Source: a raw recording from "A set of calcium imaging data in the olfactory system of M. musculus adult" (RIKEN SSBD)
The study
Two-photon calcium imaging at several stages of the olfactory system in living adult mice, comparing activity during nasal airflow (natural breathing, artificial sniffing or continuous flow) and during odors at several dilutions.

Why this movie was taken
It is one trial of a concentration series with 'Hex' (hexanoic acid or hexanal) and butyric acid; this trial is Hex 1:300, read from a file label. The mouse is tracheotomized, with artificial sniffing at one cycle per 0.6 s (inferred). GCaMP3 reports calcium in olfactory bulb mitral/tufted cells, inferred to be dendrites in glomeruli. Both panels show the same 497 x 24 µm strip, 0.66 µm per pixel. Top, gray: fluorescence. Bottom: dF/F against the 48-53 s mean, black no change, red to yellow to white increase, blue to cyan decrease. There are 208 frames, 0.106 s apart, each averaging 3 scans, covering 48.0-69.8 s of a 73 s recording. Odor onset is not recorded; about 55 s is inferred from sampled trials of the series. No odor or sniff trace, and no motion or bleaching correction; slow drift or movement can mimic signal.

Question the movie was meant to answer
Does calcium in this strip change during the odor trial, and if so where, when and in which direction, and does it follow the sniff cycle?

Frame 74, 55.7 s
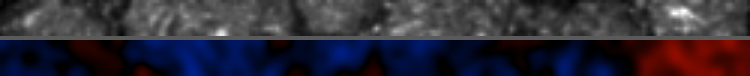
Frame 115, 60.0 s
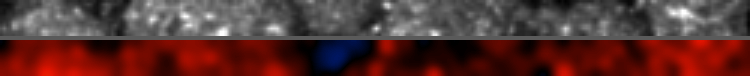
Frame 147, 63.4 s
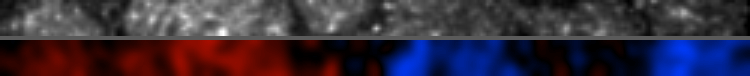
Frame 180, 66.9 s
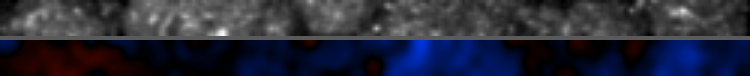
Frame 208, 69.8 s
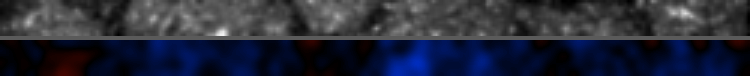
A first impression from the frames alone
The strongest response of the trial begins abruptly near the inferred odor end, in a glomerulus first suppressed by odor. This glomerulus dips below baseline at 55.4-56.0 s, builds slowly from about 58 s, then jumps from 9 to 24% at 60.9-61.1 s, peaks near 43% at 62.4 s and is falling by 63.4 s. The jump is much faster than the slow build-up, so late adaptation or slow odor arrival explains it poorly. An off-response, rebound from inhibition, or removal of odor antagonism at the receptor could each do this. A valve or airflow transient is a mundane alternative.

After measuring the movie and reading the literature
Smell-relay glomerulus surges as the odor ends
In one mouse, one relay station of the smell system was slightly quieted when an odor arrived and became more active around the odor's inferred end than at any time during it, in 5 of 5 trials with two odors, though the cause is untested.

What is untested comes first. No valve log, blank trial, varied duration, input imaging or GABA block exists, so odor end is read from other glomeruli and the mechanism is inferred.

The surge itself is real. In the large glomerulus, activity averaged over each sniff sits at 10-12%, then goes to 26, 33 and 34% from the sniff starting at 60.97 s. That is the largest step among 31 sniffs of the trial, and the 43% peak is the highest in the strip. Drift is below 0.1 um and saturation negligible. Averaging three scans and blurring by 4 um cannot create a rise lasting seconds, and all quarters of the glomerulus rise.

Biology supplies the clock. With butyric acid, a neighbour fires tonically through the odor and collapses within two sniffs near 61.0-61.8 s. With Hex, the rightmost glomerulus falls at that time. So odor lasted about 6 s, and the surge begins in the sniff where the responder starts to fail.

In 5 of 5 trials the glomerulus dips early, rises at the inferred end, and is higher after than at any time during odor. The steepest rise falls in the end sniff or the next in 4 of 5. The exception matters: in Hex 1:8100 the largest step comes at 59.45 s, with odor on. Both Hex trials also climb during odor, to 12 and 21%, and end at the same level despite a 27-fold dilution difference. The Hex surge is therefore a delayed ON component plus an OFF component; butyric acid gives the clean OFF case. The original trial's dip is barely beyond baseline.

Across the strip, 13 of 16 early-suppressed glomerulus-trials rise at the end, against 3 of 14 not suppressed. These are not independent, but fit release from suppression. Exceptions exist in both groups. A valve transient explains it poorly: G4 rises after 3 of 3 butyric-acid trials and falls after 2 of 2 Hex, G3 the reverse. Sniff phase does shift in some glomeruli during Hex, so an airflow contribution cannot be dismissed without a blank.

The likeliest cause is disinhibition when excited glomeruli shut off. Relief of receptor suppression is a serious rival, since M/T suppression usually mirrors glutamate input (PMC8059884).

OFF responses are known: juxtaglomerular neurons show them with proven offset locking (PMC3578271), and M/T cells signal concentration decrements (PMC6397952). The source paper was unavailable. What remains new is a repeated OFF pattern in pooled M/T glomerular signals under fixed sniffing, from one strip, one mouse and one trial per condition.

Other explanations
1. Relief of receptor antagonism or inverse agonism, so sensory neurons themselves rebound to airflow: about 30%. For: PMC8059884 found M/T suppression nearly always mirrored in glutamate input. Nothing here tests it.
2. Valve or airflow transient: about 10%. For: no blank; G2 rises with both odors; at the end most suppressed glomeruli rise together; in Hex trials the sniff phase of G4 and G5 shifts during odor by about 50 degrees and returns. Against: G4 rises after 3 of 3 butyric-acid trials and falls after 2 of 2 Hex; G3 does the reverse; G6's sniff phase is nearly steady in Hex; the sniff period stays 0.60 s.
3. Slow recruitment or late odor arrival unrelated to removal: about 12% for the Hex 1:300 surge alone. For: Hex 1:8100 steps at 59.45 s with odor on. Against: the three butyric-acid trials, which stay at or below 4.4% until the end.
4. Motion, focus, bleaching, saturation, display: below 3%.
5. Spontaneous event: below 3%, given 5 of 5 timing.

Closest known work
Nearest: PMC3578271 (opened at passages): juxtaglomerular neurons in mouse bulb show OFF and INHIBITED responses; varying odor duration proved offset locking. Same: calcium rise at odor offset in the glomerular layer. Differs: cell bodies of juxtaglomerular neurons, not pooled M/T dendrites at fixed sniffing. What is left as new: sniff-by-sniff timing in M/T glomeruli and odor-dependent sign in neighbours, in one strip.
PMC6397952 (opened): some M/T cells signal concentration decrements, likened to OFF selectivity. Differs: spikes, awake.
PMC8059884 (opened): suppressive, facilitating and prolonged glutamate input to M/T, slow rise with hexanoic acid; no offset surge in passages read.
PMC8127944 (opened): allows 1 s after the plume because inhibition can induce rebound in tufted cells (citing Cavarretta 2018).
PMC3610170 (opened): offset signals in awake mice can come from sniff bursts; fixed artificial sniffing argues against that here.
PMC7335155 (opened): receptor antagonism in mixtures.
PMC4219419, PMC8275716: no match for offset terms. PMC7073388: decay after odor end only.

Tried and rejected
Sniff ripple (per-sniff means). Drift or focus. Saturation. Global brightness change (neighbours move oppositely). Processing: the 3-scan mean blurs by about 0.1 s and the 4 um blur mixes only near borders; neither can make a rise lasting seconds, and all four quarters of G2 rise. The excerpt (48.0-69.8 s) contains both odor edges. Colour decoding is approximate, and undersubtracted offset shrinks percentages but not timing or sign. Early response versus offset change across 30 glomerulus-trials (Spearman -0.76) is not used: odor-excited glomeruli must fall. Butyric-acid dilution grading (18.2, 10.5, 8.2) is confounded with trial order and rests on one trial each.

